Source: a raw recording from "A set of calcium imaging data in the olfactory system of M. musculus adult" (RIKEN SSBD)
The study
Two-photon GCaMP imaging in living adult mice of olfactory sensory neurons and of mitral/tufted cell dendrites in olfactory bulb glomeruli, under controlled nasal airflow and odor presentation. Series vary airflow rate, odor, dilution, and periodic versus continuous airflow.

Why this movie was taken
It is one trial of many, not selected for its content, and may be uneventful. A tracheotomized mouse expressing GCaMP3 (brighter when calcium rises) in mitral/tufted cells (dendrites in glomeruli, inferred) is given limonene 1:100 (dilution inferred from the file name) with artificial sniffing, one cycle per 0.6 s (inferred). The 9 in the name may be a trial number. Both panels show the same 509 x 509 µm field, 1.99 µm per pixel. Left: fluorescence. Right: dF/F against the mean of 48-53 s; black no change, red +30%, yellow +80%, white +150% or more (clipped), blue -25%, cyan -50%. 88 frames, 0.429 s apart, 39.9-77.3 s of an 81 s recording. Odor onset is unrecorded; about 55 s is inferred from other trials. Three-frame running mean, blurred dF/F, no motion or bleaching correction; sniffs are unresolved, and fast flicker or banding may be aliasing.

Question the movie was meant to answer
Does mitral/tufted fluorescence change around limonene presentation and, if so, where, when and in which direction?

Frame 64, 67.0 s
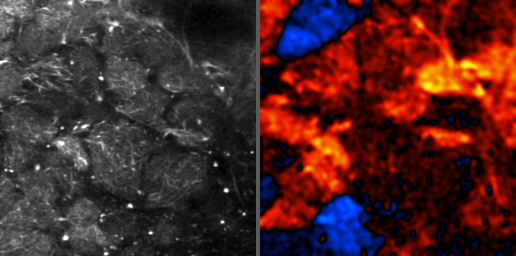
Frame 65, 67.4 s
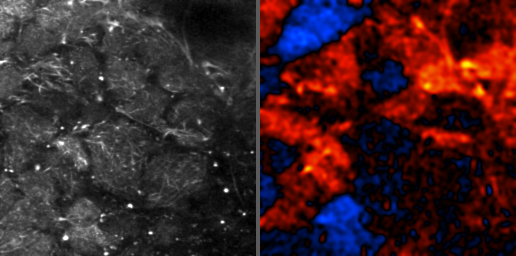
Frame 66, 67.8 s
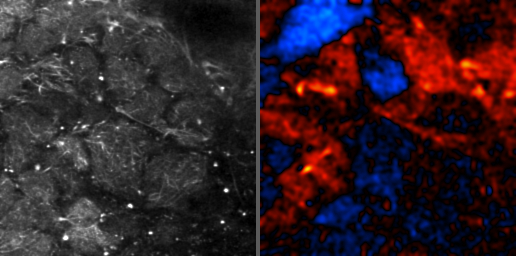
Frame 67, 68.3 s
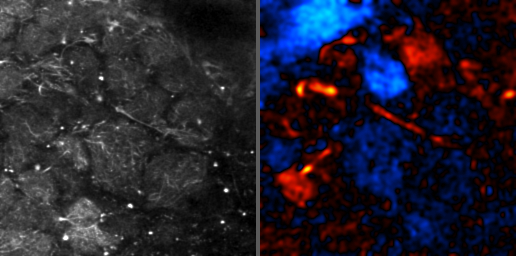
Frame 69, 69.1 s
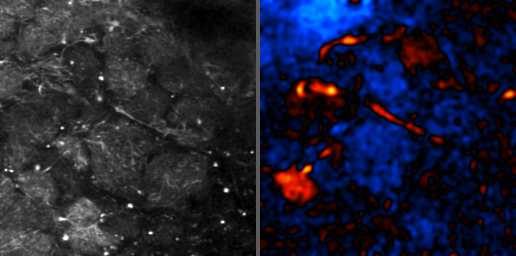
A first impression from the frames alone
One glomerulus responds to odor, fades during the pulse, then responds again when odor ends. Seen: these tufts exceed 60% early, decline faster than their neighbours to about 15% at 67.4 s, then climb to about 29% by 68.7 s while adjacent excited glomeruli fall. They hold for about a second and fade over several seconds. A second rise cannot be slow indicator decay. Inference: strong inhibition or presynaptic suppression builds during odor and is released at offset. A dose effect is also possible, with receptors passing back through a more effective concentration as odor clears.

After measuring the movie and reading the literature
One glomerulus brightens again when the smell ends
In one mouse and one trial, one of 14 strongly odor-excited regions of the olfactory bulb lit up at the start of a limonene pulse, faded during it, and clearly lit up a second time just as most of the others switched off; why is untested.

The tests that would identify the cause (repeats, other durations and dilutions, an odor sensor, sensory-axon imaging) could not be run. What follows is one glomerulus in one trial.

During limonene, most mitral/tufted regions in this field brighten at about 55.4 s, sag, and switch off between 67.0 and 68.3 s, while a brightly labelled cluster is suppressed and recovers in those frames. One glomerulus at the left edge responds strongly at onset (69% on the colour scale, 107% in gray units), fades to about a fifth of its peak, then rises again as its neighbours collapse: 14% to 29% on the colour scale, 19 to 43% in gray units. It holds for about a second and declines with a time constant near 3 s, against about 0.7 s in two neighbours, though two other regions are also slow (1.6 and 2.6 s).

Among 14 boxed regions that exceed 50%, this is the only clear second rise filling a glomerulus; a rim tuft rises 14 points, one region is equivocal, one undershoots and recovers, and ten do not rise. The rise is about three times the largest comparable baseline rise in that glomerulus and has no counterpart on its plateau. It fills all quadrants with a sharp border while the surround falls. Shifts are at most a quarter pixel, and a running mean cannot turn a fall into a rise, though it blurs timing by about 0.4 s. The first reader's numbers hold; "lower" is loose.

Why it happens is unsettled. Release of suppression at offset is my first choice, a little under one half: it fits the timing and a published suggestion for mitral/tufted offset responses. Against it, the glomerulus never dips below baseline, and other regions fade strongly without rebounding. A dose effect is nearly as likely: non-monotonic glomeruli are common, and thinning odor could re-excite a sensitive one, although those described are smaller throughout odor, while this one starts large. A receptor off-response or two overlapping cell groups remain possible.

No other movie is available and the source paper was not found. Offset excitation and adaptation to long odors are known. The nearest paper, PMC13066794, already mentions ON excitation turning into OFF activation. What is left is one clean single-trial example of excited, faded and re-excited in the same glomerulus: a new case of a known kind.

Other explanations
1. Dose effect, about 33%. A sensitive glomerulus is over-driven at 1:100 (sensory-axon depolarization block, or feed-forward inhibition that grows with dose) and passes back through its effective concentration as odor clears. For: non-monotonic mitral/tufted glomeruli are common (PMC11908152), and a 3 s tail fits lingering odor at a sensitive glomerulus. Against: that paper says its non-monotonic drop is not rapid adaptation but a smaller response throughout odor; here the first response is large and fades over 10 s. It overlaps with the first choice; only an odor trace and a dilution series would separate them.
2. Sensory receptor off-response or valve/airflow transient, about 13%. A transient would be expected in more glomeruli, yet 1 of 14 strongly excited regions clearly rises. A glomerulus-specific receptor off-response is not excluded.
3. Two overlapping cell groups, ON and OFF, in one glomerulus or stacked in depth, about 7%. Offset pattern correlates 0.76 with mid-odor and 0.55 with onset: largely the same processes, but some redistribution is possible.
4. Motion, focus, spill-over or running mean, about 2%. Shift at most about 0.25 px; sharp border; ring around it and lower-left neighbour fall; averaging cannot create a rise (reasoning).
5. Slow indicator decay: excluded, because the signal rises.

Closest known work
Nearest: PMC13066794 (opened): two-photon imaging of mouse mitral/tufted dendrites in glomeruli (GCaMP6f), 5 s odors. Distinct sub-populations respond to onset and offset; ON and OFF responses are anticorrelated; the discussion mentions "transition from ON excitation to OFF activation or inhibition" and suggests release of inhibition. Same: cell type, compartment, offset excitation. Differs: other odors, shorter pulse, no tracheotomy mentioned in the passages read. Left as new: only one glomerulus shown excited, faded, then excited again in one trial, which I did not see described in the passages read.
PMC11908152 (opened): mitral/tufted glomeruli non-monotonic in concentration are typical, nearly half; supports the dose rival; no match for offset, OFF response or rebound.
PMC3578271 (opened): OFF responses in juxtaglomerular neurons, tied to offset by varying duration; rebound firing in 4 of 7 inhibited cells. Different cells.
PMC8059884 (opened): adapting, facilitating, biphasic and prolonged glutamate input to mitral/tufted dendrites; no second rise at offset in the passages read.
PMC5719977 (opened): mitral cells adapt to about 50% by 15 s; no match for offset terms.
PMC6397952 (opened): mitral/tufted cells responding to increments or decrements of concentration.
PMC8127944 (opened): cites excitatory rebound in tufted cells after inhibition; its concentration-tracking analysis uses the middle of the plume.
PMC5890244 (opened): analyses restricted to the first sniff cycle.

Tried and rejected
An onset-offset pixel correlation of 0.00 with a late-odor/offset correlation of 0.82 first suggested different tufts at onset and offset. The core then included part of a bright process near (48,169) that stays lit throughout odor; with a stricter core the value became 0.55, so the claim was dropped.
"Fades more than every neighbour" was narrowed: a weakly excited region at (195,115) fades further.
"No other region rises" was narrowed: a rim tuft rises 14 points, and some thin processes are bright after offset.
The region at (165,52) is not counted as a repeat (7 points, within its baseline range).
The 3-of-186-tile count is weak evidence alone, because about a tenth of tiles show a 12-point rise in baseline.
Motion, saturation, frozen frames and the running mean were checked and rejected. Indicator decay was rejected because the signal rises.

